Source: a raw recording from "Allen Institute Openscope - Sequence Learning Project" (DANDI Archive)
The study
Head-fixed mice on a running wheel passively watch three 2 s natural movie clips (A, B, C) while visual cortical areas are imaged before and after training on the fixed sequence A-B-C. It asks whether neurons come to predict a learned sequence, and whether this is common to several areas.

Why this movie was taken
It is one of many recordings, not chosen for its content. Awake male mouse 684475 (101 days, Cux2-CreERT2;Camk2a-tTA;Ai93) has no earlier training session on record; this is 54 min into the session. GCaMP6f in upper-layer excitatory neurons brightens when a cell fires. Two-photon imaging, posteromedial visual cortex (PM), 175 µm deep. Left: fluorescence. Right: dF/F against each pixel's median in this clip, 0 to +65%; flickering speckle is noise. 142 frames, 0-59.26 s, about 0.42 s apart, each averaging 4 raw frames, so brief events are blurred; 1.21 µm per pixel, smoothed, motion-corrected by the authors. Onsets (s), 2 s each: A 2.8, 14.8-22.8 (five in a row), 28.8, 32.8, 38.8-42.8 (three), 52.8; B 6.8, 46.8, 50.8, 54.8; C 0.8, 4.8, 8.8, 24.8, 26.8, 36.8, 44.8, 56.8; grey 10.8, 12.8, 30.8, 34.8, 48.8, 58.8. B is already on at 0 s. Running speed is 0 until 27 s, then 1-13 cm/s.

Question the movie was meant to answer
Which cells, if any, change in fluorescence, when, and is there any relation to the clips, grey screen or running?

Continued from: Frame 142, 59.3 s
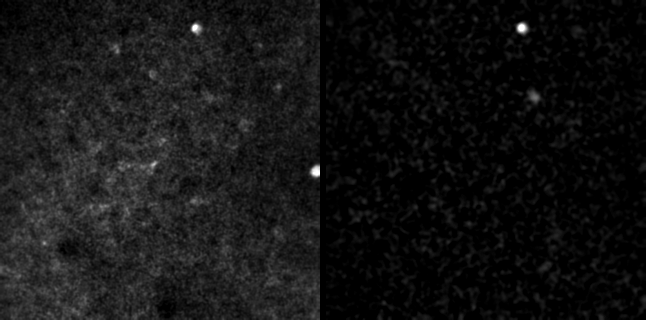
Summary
Upper-layer PM neurons admit calcium when they spike, so GCaMP6f reports sparse firing that passes from cell to cell within each 2 s clip. The same cells return at the same moments of their clips. One soma rises about 0.5-1.3 s into C and peaks later, in all eight C showings. Another fires within about 0.6 s of onset in all twelve A showings. A group of small compartments, probably dendrites, lights together 1.1-2.0 s into B in all five B showings (0.0, 8.0, 47.9, 52.1, 55.9 s). Less reliable cells fill other phases: mid-A somata at 0.6-1.0 s, a vessel-side soma at about 1.2-1.7 s into A, and an angular soma about 1 s into C.

These links hold before and after running began at 27 s. During running a corner soma fired late in all six A showings, after one weak response in six at rest. The edge neuron burst twice (31.5, 55.1 s), filling dendrites that cleared before its soma. Activity often fell near zero during running (36.1, 50.4 s), so locomotion alone did not sustain it.

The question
Many somata and neurites change, and the clips set much of the timing. The late-C soma, early-A soma and B group are the best links; with clip labels shuffled, each has p<0.001, though they were picked after inspection. An independent check supports them: another recording of the same PM field a week later, with the mouse at rest, shows the late-C soma, early-A soma and B group again active at similar phases of the same clips. In other recordings, most AM and PM neurons are tuned to movie segments, and movie tuning persists in immobile mice [PMC10619982].

Grey is quieter, with exceptions (12.6, 13.9, 31.9 s). One neurite fired in two grey periods (12.6, 31.9 s), and the late-C soma fired weakly outside C (8.0, 12.6, 34.9 s). More cells and compartments were active per frame during clips once running began, with little change in grey. That resembles running-related gain in V1 excitatory cells [PMC5030095], but with one rest-to-run transition, time and repetition are not separated from running. Clip order was random here, and sequence prediction is not shown.

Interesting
1. The edge neuron has high resting fluorescence but changes only in two large bursts, each seen within 0.7 s of A ending, while ten other A endings drew none. This could mean heavy GCaMP expression, poor cell health or a weak A-offset preference. I am confident of the bursts and unsure of the cause. Many A endings, nuclear GCaMP filling and targeted electrical recording would test it.

2. The B compartments have fixed membership, fire at rest and during running, and precede a neighbouring soma that rises late in B (48.3-48.8, 52.5, 56.3 s). Focus shifts from running cannot explain them. They could be branches of an out-of-plane neuron or separately driven processes. Confidence is high for the B link and low for the source. Fast multi-plane imaging with sparse labelling would trace them.

3. The corner cell's strong late-A responses appeared only after running began, although late A was sampled in every rest showing. It also fired late in B (48.3 s). Running or arousal may raise its gain, or slow drift at the field's edge may have exposed more of it. Confidence is moderate for the change and low for the cause. Interleaving A during rest and running, with pupil tracking, would separate these.

